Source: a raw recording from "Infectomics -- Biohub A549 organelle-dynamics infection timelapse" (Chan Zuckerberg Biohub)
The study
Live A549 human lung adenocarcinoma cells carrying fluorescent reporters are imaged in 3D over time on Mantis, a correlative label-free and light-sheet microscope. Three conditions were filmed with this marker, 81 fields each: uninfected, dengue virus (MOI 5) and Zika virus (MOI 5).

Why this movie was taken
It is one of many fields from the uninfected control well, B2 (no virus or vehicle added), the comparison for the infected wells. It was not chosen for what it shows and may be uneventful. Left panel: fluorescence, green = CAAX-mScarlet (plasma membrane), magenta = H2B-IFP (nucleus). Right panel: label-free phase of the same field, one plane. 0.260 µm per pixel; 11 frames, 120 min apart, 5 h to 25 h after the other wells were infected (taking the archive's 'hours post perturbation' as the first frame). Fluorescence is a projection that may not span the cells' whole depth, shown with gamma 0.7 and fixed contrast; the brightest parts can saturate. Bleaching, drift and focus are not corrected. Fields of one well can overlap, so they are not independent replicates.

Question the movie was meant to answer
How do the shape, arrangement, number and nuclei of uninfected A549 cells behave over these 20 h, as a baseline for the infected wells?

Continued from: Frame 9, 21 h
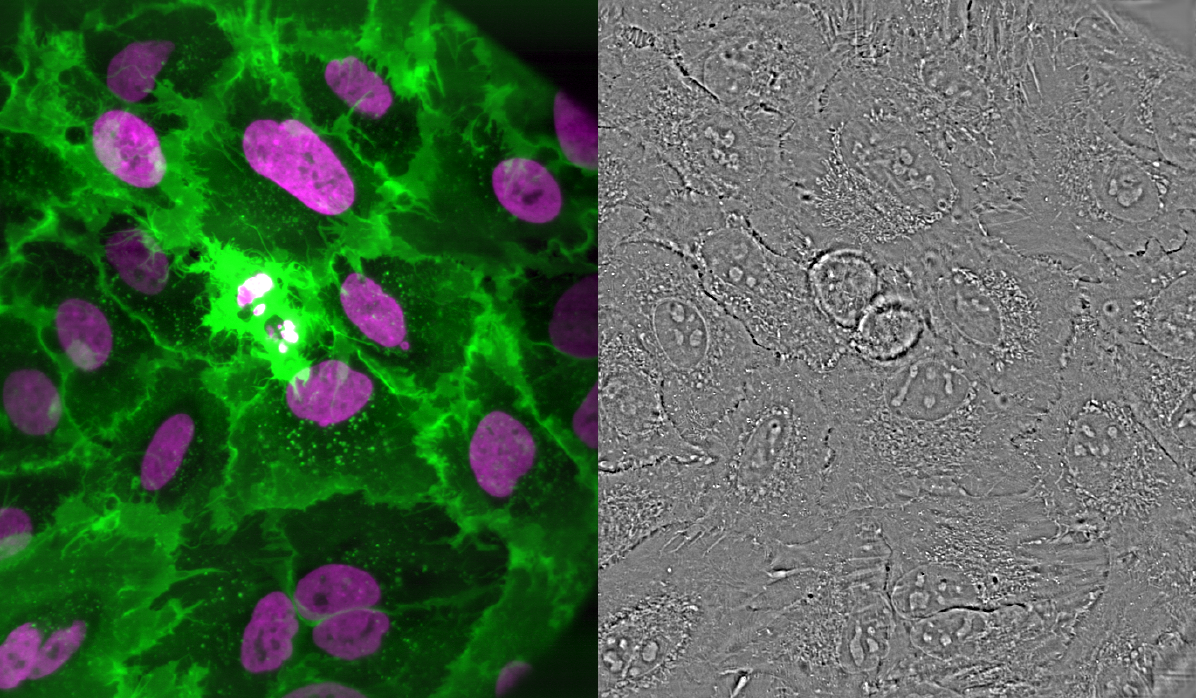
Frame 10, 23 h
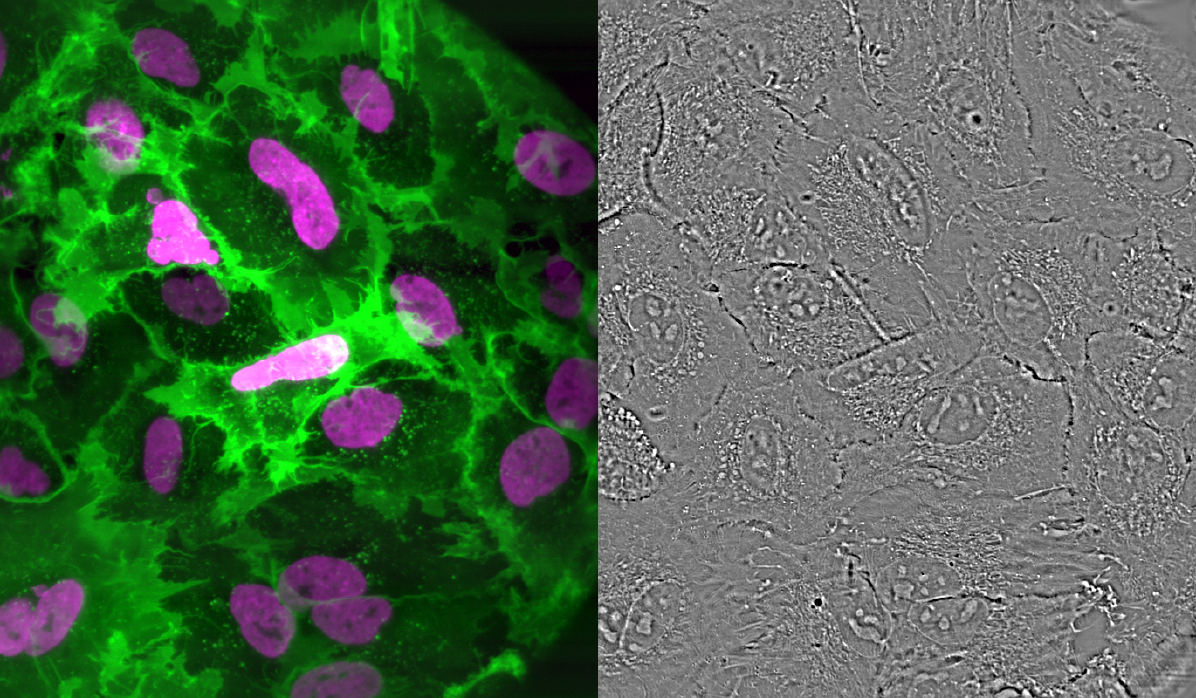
The strongly labelled cell has probably completed division, and its daughters have left mitosis, separated and flattened within 2 h. In place of the paired spheres are two spread cells with bright, no longer clumped H2B, which fits early G1 and makes the apoptosis raised at 21 h unlikely. One nucleus is elongated beneath intense CAAX-mScarlet; the other is lobed, with a small H2B body beside it, probably a micronucleus. That asymmetry supports missegregation, perhaps from the separate chromatin pieces at 21 h, arising here without virus. The second cell's membrane signal is weaker, but its H2B is as bright as its presumed sister's and brighter than in any other cell, which supports their kinship. A tapered tail and a straight phase-dense strand also run between them, possibly stretched membrane or the remaining intercellular bridge.

A dim neighbour's nucleus has moved in between, so the sisters are already exchanging neighbours. The large nucleus above has become narrow-waisted, probably squeezed by crowding or cytoskeletal tension. The upper central daughter's small bud is still attached at the edge of its nucleus, so it has now lasted at least 6 h, as a stable bleb or attached micronucleus would.

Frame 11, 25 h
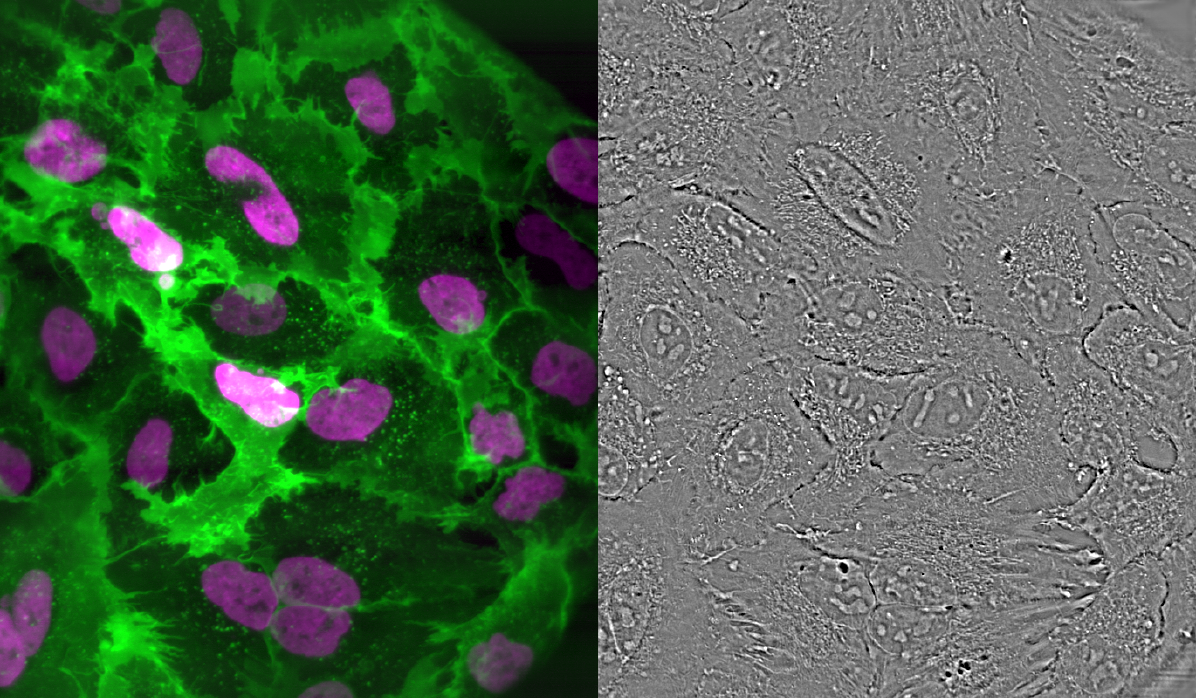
The divided cell's daughters are settling into interphase while their nuclei remodel. The upper daughter's nucleus has drawn its lobes into a smoother oval, but small H2B bodies now lie at both ends. One seems to come from a terminal bump seen at 23 h, so a bud may have detached as a micronucleus. The sister's nucleus has become shorter and broader, while its cell has withdrawn its inward arm and spread a fringed lamella the opposite way. The straight phase-dense strand between them is gone, which fits bridge abscission or retraction.

To their right, two small, bumpy nuclei occupy the place of one smooth nucleus, probably another division with daughters in early G1, though mitosis was not caught. The large nucleus above is more deeply notched, but not split.

Across 20 h, this uninfected field supports a baseline of migration, neighbour exchange, several probable divisions and near closure of the sheet. Lobed nuclei and probable micronuclei therefore cannot by themselves signal infection.

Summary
Uninfected A549 cells turned a loose, partly empty layer into a nearly continuous sheet by crawling, spreading and dividing. At 5 h they were flat with open substrate between them. A cell at the bottom was probably in prophase at 7 h, and by 9 h it and the central cell had probably divided. At 11 h one cell had rounded on retraction fibres and another at the bottom edge held condensed H2B; by 13 h two spread interphase cells lay in the first one's place. Another cell at upper left probably divided between 13 h and 15 h. Meanwhile, to 19 h, ruffled lamellae advanced, rears detached, cells exchanged neighbours and nuclei moved with or within their cells. The strongly labelled cell turned, spread broadly by 17 h and appeared as paired refractile spheres at 21 h. Two flattened cells with decondensed H2B followed at 23 h, so rounding, division and respreading probably took under 4 h. By 25 h another division had probably occurred near them. Neighbours kept filling vacated space, so the sheet stayed fluid even when crowded. Death was not established in any cell.

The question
The movie answers partly. Cells changed from spread with free margins (5 h) to closely packed, overlapping and still motile (15–25 h). Visible nuclei rose from about 14 to about 25, combining divisions with cells entering the field or the field shifting, so this is not a growth rate. Most nuclei were smooth and nucleolated, but lobes and notches recurred throughout, and buds or probable micronuclei were seen from 17 h; one bud persisted to 25 h. Division is best supported at 7–9 h (bottom cell), 11–13 h and 21–23 h. Two-hour gaps leave other divisions and some identities inferred. One control field, without its infected counterparts, cannot set rates or show an infection effect.

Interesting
1. The strongly labelled cell's H2B lay in uneven clumps at 21 h, and small H2B bodies flanked one daughter's nucleus by 25 h. This could be chromosome missegregation, or nuclear budding after division. Confidence is moderate. Imaging every 2–5 min through full depth, with lamin B1, centromere and cGAS markers, would distinguish them.

2. Three nuclei at the bottom stayed pressed together from 13 h to 25 h while neighbours moved. Two are probably sisters from the 7–9 h division, and the third probably a daughter of the cell with condensed H2B at 11 h. CAAX and phase lines between them favour separate, tightly apposed cells over failed cytokinesis. Confidence is moderate for separate cells, low for the third one's origin. Full-depth membrane stacks or photoactivated cytoplasmic tracer would tell.

3. The large upper nucleus was oval at 15 h but deeply notched at 25 h, after it moved toward the divided cell's space. Local cytoskeletal squeezing is plausible, and high ploidy may contribute. The change is clear, its cause uncertain. Actin and lamin imaging, myosin inhibition and DNA-content measurement would test this.

